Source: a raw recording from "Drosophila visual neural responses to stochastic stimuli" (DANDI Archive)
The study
The authors manipulate ion channel expression in single neuron types of the fly's motion-detection circuit and ask how the timing of excitatory and inhibitory inputs relates to the speed tuning of the direction-selective T4 and T5 cells. Tm3 neurons are excitatory medulla inputs to T4, which responds to moving light edges.

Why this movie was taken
It is one of many recordings of neural responses to visual stimuli, here from a female control fly with no manipulation listed (Tm3_GC6f); other flies in the set overexpress the potassium channel slowpoke in Tm3. Tm3 neurons in the optic lobe of the living fly express GCaMP6f (brighter when calcium rises), imaged by two-photon microscopy at 930 nm. One greyscale fluorescence panel. The clip is an excerpt (raw frames 6005-6784 of 10105), 4 raw frames averaged per movie frame, about 0.31 s apart, 0 to 59.69 s, assuming 13 Hz (a series header says 3 Hz, taken to be an error). Averaging hides faster changes. Light smoothing, fixed contrast; frames appear already motion-corrected, so jumps or black margins may occur; bleaching not corrected. Horizontal stripes or uniform flicker are probably stray stimulus light. Stimulus identity and times are not stored; scale and orientation are unknown, and no structures are labelled. The clip was not chosen for its content and may be uneventful.

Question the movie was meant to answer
How does calcium in Tm3 neurons of a control fly vary over time during a visual stimulus session, and where in the field?

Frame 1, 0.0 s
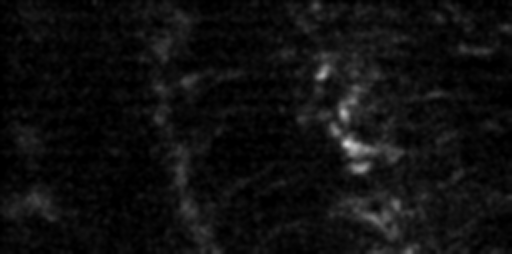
Tm3 neurons are columnar ON cells that carry light-increment signals through the fly's optic lobe. From other work, photoreceptors drive lamina neuron L1, whose glutamate inhibits its targets. Brightening quiets L1, which relieves Tm3 of that inhibition, so Tm3 depolarises and calcium rises; GABAergic inhibition elsewhere in the network also helps make Tm3 an ON cell [PMC6845231]. Tm3 receives input in medulla layers M1 and M5, releases acetylcholine onto T4 in M10, and sends an axon on to the lobula. T4 compares this excitation with differently timed inhibition from neighbouring columns to compute direction. The study asks how channels such as slowpoke, which helps repolarise neurons, shape that timing; this control fly gives the unmanipulated calcium dynamics.

In this first frame, Tm3 processes form a faint, patchy, nearly continuous band where neighbouring columns arborise side by side, probably layer M1. Dim rounded patches just outside it are probably Tm3 cell bodies. Thin neurites cross the gap to a curved chain of brighter patches, probably arbors in a deeper layer such as M5, and others continue beyond it. GCaMP6f is low in the band, consistent with resting calcium, but brightness also reflects expression and focal depth, so one frame cannot show that the brighter patches are more active.

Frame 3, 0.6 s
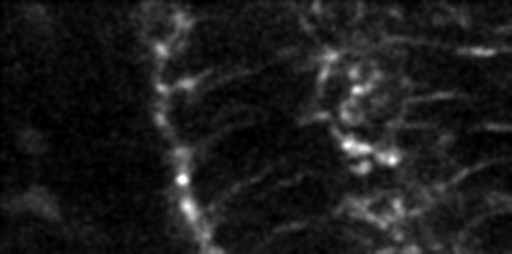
Tm3 neurons are probably depolarised together across many columns: the band brightens about threefold within 0.6 s, with most of the rise already present at 0.3 s, and resolves into a string of compact spots, the strongest in its lower half. Upper chain swellings, the chain's far end and the distant neurites rise in the same 0.6 s. GCaMP6f can report calcium entry this fast, and a light increment or contrast over a wide area would drive neighbouring Tm3 cells nearly together, in both layers where they arborise.

A shift of the brain in depth is a weaker explanation. The sites that were already bright, such as the chain's bend and the small spot beneath it, stay in place and brighten by only about a third or less, and the rounded patches outside the band, probably cell bodies, by about a fifth. The chain looks rearranged mainly because swellings that were almost dark at rest light up beside these steady sites. The neurites belong to the same cells and carry the same indicator, so their appearance also fits rising calcium. A small shift could still add to it.

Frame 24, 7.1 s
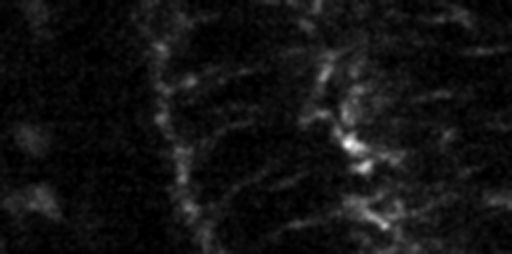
Tm3 neurons hold raised signal for about 5 s and then fall together, probably because the drive that depolarised them ends and calcium is cleared. The band peaks again at 5.5 s, drops sharply by 6.2 s and by 7.1 s has lost about 60%; the upper chain swellings, the chain's far end and the long neurites fall with it. The chain's bend loses only about a sixth over that time, the small spot beneath it keeps its brightness, and the rounded patches outside the band change little. Falling light or a lost focal plane should not pick out the recently brightened processes among steady neighbours, so this selective fall is good evidence for a calcium decline.

The dips within the bright period, at 1.5 and 3.1-3.4 s, are harder to read. The band halves between 2.8 and 3.4 s and recovers by 4.9 s, but the bend, the spot beneath it and even the rounded patches dim by about a quarter to a third at the same moment. Weaker excitation of Tm3 may contribute to these dips, but part of them is a change in brightness or focus shared by the whole field.

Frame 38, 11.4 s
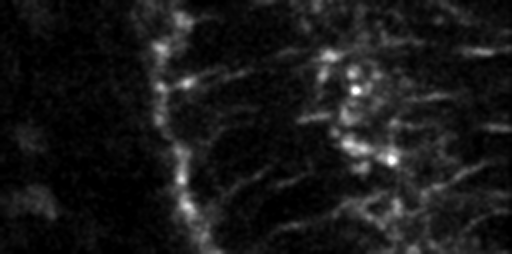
Tm3 processes brighten together again after a slow decline, most likely a shared calcium rise. The band fades further to about 9 s, as expected when calcium and the indicator relax over a second or two, and stays low. It then doubles in a single 0.3 s step at 10.5 s and remains bright to 11.4 s. The upper chain swellings, the chain's far end and several distant neurites step up in the same frame, so both layers are recruited at once, within the time resolution here. A stimulus reaching many columns and relieving Tm3 of L1 inhibition would produce such a joint rise.

The chain is not uniform. Its upper swellings and far end light up where dim signal already lay, while the bend and the spot beneath it brighten briefly by a fifth or less and are back near their earlier level by 11.4 s. The spots keep their order and the steady sites keep their places, which argues against a new focal plane. The same swellings lit up in the first bright period, so Tm3 arbors respond at fixed sites, and the dimming between was reversible.

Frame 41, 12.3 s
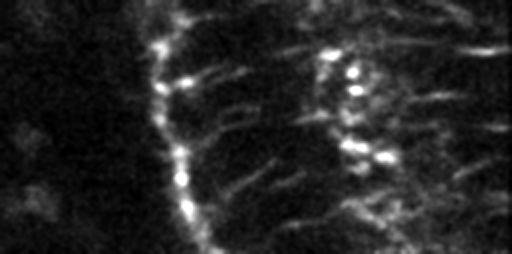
Tm3 neurons reach their strongest signal so far, but this surge is only partly a calcium event. After 11.4 s the band's spots brighten through 12.0 to 12.3 s, nearly doubling without changing order, and the upper chain swellings and far end rise with them. A renewed increment of light arriving while calcium was still high would depolarise the cells again and add to the raised level.

Structures that ignored the earlier rises now brighten too: the chain's bend and the small spot beneath it gain about half, and the rounded patches outside the band about a third. Those sites had stayed nearly level when the whole band switched on, so their gain points to a change in brightness or focus across the field. The band rises more than they do, and most strongly in its compact spots, which leaves room for real calcium entry on top. Many spots are also near the display limit, so the size of this rise cannot be read directly.

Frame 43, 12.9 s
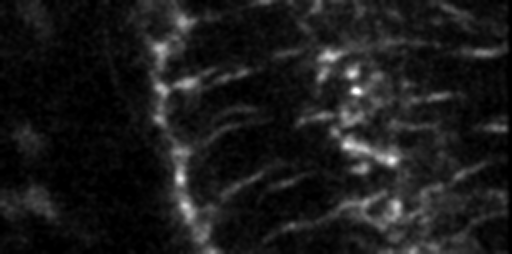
Tm3 signal falls back after the surge, by about 40% in the band over 0.6 s, in two steps at 12.6 and 12.9 s, with the spots keeping their order and positions. Tm3 is a fast, band-pass cell in other work [PMC7069908], so it could repolarise within this time as L1 or GABAergic inhibition returns, with potassium channels helping, while pumps clear calcium. Indicator kinetics and averaging prevent reading the voltage time course from it.

The fall is not confined to the responsive processes. The chain's bend and the spot beneath it lose about 30%, the rounded patches outside the band about 10-20%, and most long neurites dim as well, by a few per cent to about 40%. The surge and its reversal therefore share a field-wide component, probably slight movement or a brightness change. The band falls more than the steady sites do, so some calcium decline is likely, but its size is uncertain. Band and swellings stay well above their level before 10.5 s, so the cells remain active.

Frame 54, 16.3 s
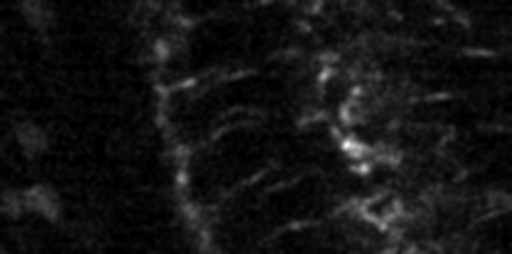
Tm3 neurons regain raised calcium by 13.5 s, hold it to 15.1 s and then lose it together, so the 12.9 s decline was a dip within a bright period of about 5 s, as long as the first one. The band drops from 15.4 s and by 16.3 s has lost about two thirds; the upper chain swellings and the far end fall as far, and so do most long neurites. Most of the drop takes about a second, which suits calcium channels closing, pumps and exchangers clearing calcium, and GCaMP6f unbinding.

A bright period this long says something about the drive. In other work Tm3 answers a 5 s full-field flash only transiently [PMC6845231], so sustained signal here suggests a changing or moving pattern that keeps exciting the cells, rather than one lasting step of light.

The fall is selective. The chain's bend and the spot beneath it lose only about a quarter and remain bright, and the rounded patches outside the band dim less than the band does. The bend therefore looks steady because it barely takes part, from dense indicator or high resting calcium, and the fading of the other processes is mostly calcium.

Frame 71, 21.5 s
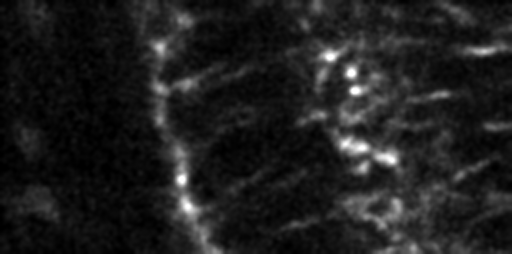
Tm3 neurons stay at low calcium until about 20 s, apart from a slight rise near 18.2 s, and then enter another shared rise, which this time spreads across the field. The lower half of the band, the chain's far end and a distant neurite reach half of their rise by about 20.6 s. The upper band and the uppermost chain swellings follow about 0.7 s later, at about 21.2-21.3 s, and all are intense by 21.5-21.8 s. The early group includes parts of both layers, so the lag runs along the layers, from one group of columns to another, rather than from band to chain. Neighbouring columns view neighbouring points in space, so a pattern that excites one part of the visual field first would produce this order.

The same swellings lit up near 11 s, and the bend and the spot beneath them kept their places through the dim phase, as repeated calcium entry at fixed Tm3 sites would predict. The rounded patches outside the band brighten slightly with the rise, probably a weak response in the cell bodies.

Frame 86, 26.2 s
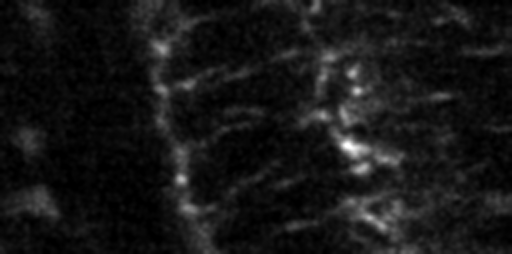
Tm3 neurons hold raised calcium for about 5 s from its onset, with a dip at 23.1-23.7 s, and then lose it abruptly. Signal in the band and chain is high at 22.2 s, recovers from the dip between 24.0 and 24.6 s and peaks again at 25.5 s. The dip is only partly neural: the chain's bend and the spot beneath it lose about a quarter or less and the rounded patches outside the band about a tenth to a quarter, while the band loses more. Weaker excitation of Tm3 and a field-wide change in brightness or focus probably coincide.

The final fall is the clearer calcium event. Between 25.5 and 26.2 s the band's signal halves, the upper swellings and far end lose almost half, and distant neurites fade, whereas the bend and the spot beneath it lose about a tenth. The patches stay at or slightly above their previous level through 25.8 s before easing, as slower calcium changes in cell bodies might. Loss of excitatory drive, with calcium clearance following, explains a fall confined to the responsive arbors better than a change of focal plane. The period repeats the one about 10 s earlier in length and ending, so Tm3 is probably following a repeating stimulus.

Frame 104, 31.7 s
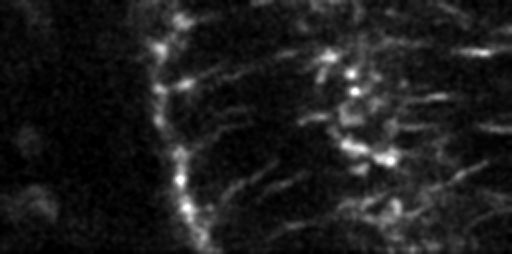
Tm3 neurons spend about 3 s at low calcium and then enter a fourth shared rise. The band and upper chain swellings are dim from 27.1 to 30.2 s, apart from a slight rise at 28.0 s that is close to frame-to-frame variation. At 30.5 s the band doubles in one 0.3 s step, the upper swellings and far end step up with it, and all are strong by 30.8 s. Band and chain cross half of their rise within one frame of each other, so the staggered start near 21 s is not a fixed property of the circuit.

Rises at 0.3, 10.5, 20.6 and 30.5 s give a cycle of about 10 s. Such regularity, with sharp starts, points to a repeating stimulus that excites Tm3 and lets calcium enter.

The bend stays bright throughout, the spot beneath it dims slightly after the rise, and the rounded patches outside the band brighten by only about a tenth to a third at the rise, while band, swellings and neurites at least double. A brain shift in time with the stimulus could contribute, but it would have to spare these steady sites, so calcium is the better explanation for the cycle.

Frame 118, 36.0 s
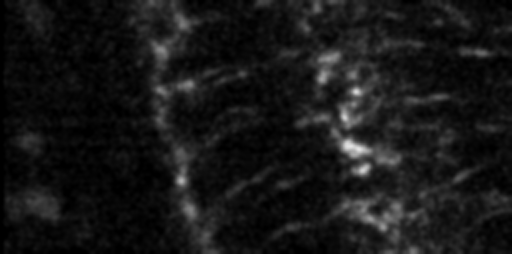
Tm3 neurons hold raised calcium to about 35.4 s and then lose it with the drive, after one sharp dip. The band and swellings climb to 32.9 s, fall abruptly by 33.5 s, when the band loses half, and recover in stages to 34.8 s. The dip is not theirs alone: the chain's bend and the spot beneath it lose about a third and the rounded patches outside the band about a fifth, briefly falling below or near their level between responses. A shared change in brightness or focus therefore contributes, with reduced Tm3 excitation possibly on top.

The later fall is different. Between 35.1 and 36.0 s the band loses about 40%, and the upper swellings, the chain's far end and distant neurites fade with it, while the bend keeps its brightness, the spot beneath it gains about a quarter, and the patches change by only about a tenth. This is the selective decline expected when Tm3 repolarises and its calcium is cleared. It ends a bright period of about 5 s, on the same 10 s cycle. The small dark margin from motion correction records a slight sideways shift and gives no direct evidence of a change in depth.

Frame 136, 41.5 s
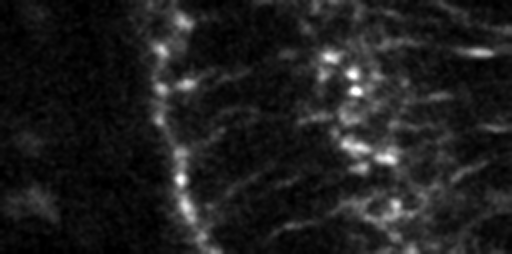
Tm3 neurons stay at low calcium for about 3 s and then enter a fifth shared rise, keeping the cycle of about 10 s. The band, upper chain swellings and far end are dim from 36.9 to 40.3 s. Signal begins to rise at 40.6 s and is strong by 40.9 to 41.2 s; by 41.5 s band spots, upper swellings and the chain's far end are all intense. Band and chain cross half of their rise within about one frame of each other, so both layers are recruited together and no order can be read.

The upper swellings brighten severalfold in place, from faint signal already visible at 40.9 s, as calcium entry at fixed sites in many Tm3 arbors would predict. Distant neurites of the same cells brighten from 40.6 s with the first band signal, so they probably share the calcium rise rather than showing an earlier movement.

The bend and the rounded patches outside the band dip slightly at 40.6 s and then recover, so a small field-wide change may accompany the onset. It is much smaller than the rise in the responsive processes.

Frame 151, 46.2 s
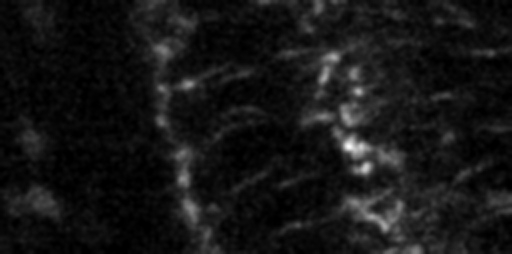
Tm3 neurons again sustain raised calcium for about 5 s and then lose it abruptly. The band, the upper chain swellings and the far end dim by 42.5 s, stay lower to 43.4 s and recover to a new peak at 44.3 s. Briefly weakened excitation or returning inhibition could do this, but the chain's bend and the spot beneath it also dim, by about a fifth, and the rounded patches outside the band by about a tenth. Part of the dip is therefore shared by the field, and the calcium change behind it is probably modest.

From 45.5 to 46.2 s the band halves, and the upper swellings, the far end and distant neurites drop with it, losing about a third to two thirds. The bend keeps most of its brightness and the spot beneath it is unchanged or slightly brighter, in the same places. This is the fourth complete bright period to end this way since 10 s, after falls near 16, 26 and 36 s. Repolarisation of Tm3 at the end of each stimulus period, followed by calcium clearance, explains a fall limited to the responsive arbors better than displaced anatomy does. The dim phases that follow therefore mostly report low Tm3 calcium.

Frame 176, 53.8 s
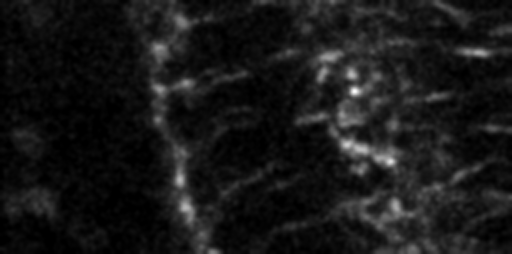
Tm3 neurons enter a sixth shared calcium rise, on the same cycle of about 10 s. From 47.4 to 50.2 s the band, upper chain swellings and far end stay dim while the bend and the spot beneath it persist. At 50.5 s the band nearly doubles in one step, and by 50.8 s band, upper swellings, far end and distant neurites are two to four times their resting level, in both layers at once. A stimulus starting over many columns and depolarising Tm3 together would explain this abrupt start.

The signal then drops at 51.1-51.4 s, so the moderate brightness there is a dip after the onset and not a stage on the way up. The bend and the spot beneath it lose about a third and the rounded patches outside the band up to a third, so much of this dip is shared by the whole field. Band and swellings recover by 51.7 s and peak at 52.6 s.

By 53.8 s they have dimmed by about a quarter, but the bend and spot have dimmed as much or more. Weaker drive to Tm3 may contribute, yet a brightness or focus change explains at least part of it.

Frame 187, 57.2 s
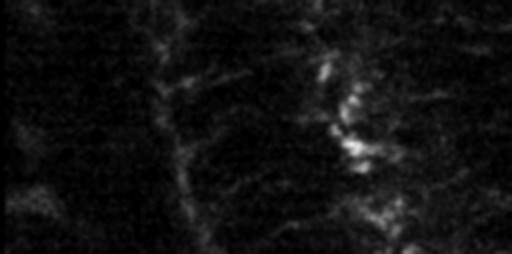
Tm3 neurons show two strong dips and recoveries late in this bright period and then lose their calcium signal. The band's spots brighten by 54.5 s, dim by almost half to 55.1 s, and brighten again through 55.4 to 55.7 s without changing order; the upper chain swellings recover less. Brief changes in excitation could gate calcium entry this fast. The chain's bend and the spot beneath it dim by about a quarter over the same 0.6 s and then rebound above their starting level, so part of the fluctuation belongs to the whole field. The rounded patches outside the band and some long neurites change less.

The fall begins between 55.7 and 56.0 s in all responsive processes together: the band and upper swellings lose about 40% in one frame and the distant neurites a similar share. The band has lost two thirds by 56.6 s and is low at 57.2 s, along the same course. The bend and spot only return from a brief peak to their usual brightness and stay in place. Tm3 repolarisation and calcium clearance fit this common start and selective end, with the bright period again lasting about 5 s.

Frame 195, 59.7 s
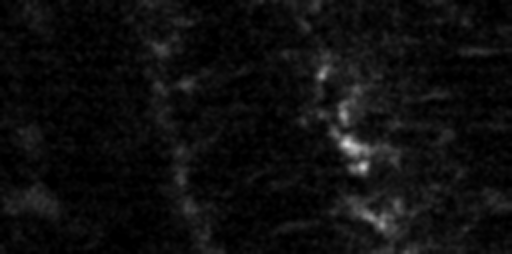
Tm3 neurons remain in the low phase of their cycle to the end of the clip, with no seventh shared rise. The band is slightly brighter at 57.5 s, dims by 57.8 s, partly recovers at 58.8 s and is very faint by 59.7 s, along the same course. Weak, incomplete recoveries also appeared near 18.2 and 28.0 s, so a small calcium entry may occur in this phase, but these are barely larger than frame-to-frame variation.

The chain's bend and the spot beneath it stay bright while the band fades. Higher resting calcium or denser GCaMP6f could explain this; nothing here separates them.

Earlier spacing would put the next rise near 60.5 s, so its absence does not break the cycle. Across the clip, control Tm3 shows shared rises about every 10 s, each lasting about 5 s and strongest in the band, the upper chain swellings and the chain's far end. They are probably calcium responses to a repeating stimulus, since steady sites beside them keep their place and brightness. Their exact calcium amplitude and what the fly was shown remain unknown.

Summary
Tm3 neurons carry light-increment signals to T4. From other work, brightening quiets L1, releasing Tm3 from glutamatergic inhibition, with GABAergic inhibition also shaping the response [PMC6845231]; Tm3 then depolarises, calcium rises and acetylcholine is released. Here, Tm3 processes form a band, probably medulla layer M1, joined by neurites to a curved chain of swellings, probably in M5. Dim rounded patches outside the band are probably cell bodies.

The band, most chain swellings and the neurites brightened together at about 0.3, 10.5, 20.6, 30.5, 40.7 and 50.5 s. Each bright period lasted about 5 s and ended near 6, 16, 26, 36, 46 and 56 s; signal fell mostly within a second, then relaxed over one to two more. Shorter dips occurred within bright periods, such as those at 3.4, 12.9, 23.1-23.7, 33.5, 42.5-43.4, 51.4 and 55.1 s. The last frame closely resembles the first, so the system returned to its starting state without obvious lasting change.

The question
Control Tm3 calcium probably varies in a cycle of about 10 s, roughly half of it high. Signal is about three times higher in the bright phases in the band and neurites, and three to three and a half times in the upper swellings and the chain's far end. The chain's bend (about 15% higher) and the spot beneath it (unchanged) barely take part, and the cell-body patches rise by about a quarter, more gradually. These steady sites keep their places while processes beside them change severalfold, so calcium explains the cycle better than a recurring depth shift, although slight movement may add to it. In the same clip window of two recordings, one from this fly and one from another control, Tm3 signal cycles at about 10 s with closely matching timing, which points to the stimulus rather than to any one fly's movement. A 5 s plateau also differs from the transient Tm3 response to a 5 s flash reported elsewhere [PMC6845231], so the drive was probably a changing pattern. Stimulus times are not stored, so no response can be assigned to a particular light event.

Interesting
The short dips are less secure than the cycle. They are largest in the band, but the bend, the spot and, more weakly, the cell-body patches dim with them, so part is a shared change in brightness or focus. In the two matched recordings the fluctuations within a bright period agree for the same cycle and not for different cycles, so something tied to the stimulus sequence causes them; steady sites there fluctuate too, so I cannot say how much is calcium. A calcium-insensitive red marker in the same cells, with stimulus logging, would test this.

Near 20.6 s the lower band and the chain's far end rose about 0.7 s before the upper band and upper swellings; other onsets were nearly simultaneous. The lag runs across columns in both layers, so a pattern reaching part of the visual field first may cause it. Confidence is moderate in the lag and low in the cause. Mapping receptive fields along the band, then comparing them with onset times, would help.

The bend and the spot beneath it stay bright when Tm3 falls quiet. They may hold dense indicator, have high resting calcium or belong to cells that the stimulus does not drive. Confidence is low. Tracing them in a volume and testing local flashes would separate these possibilities.

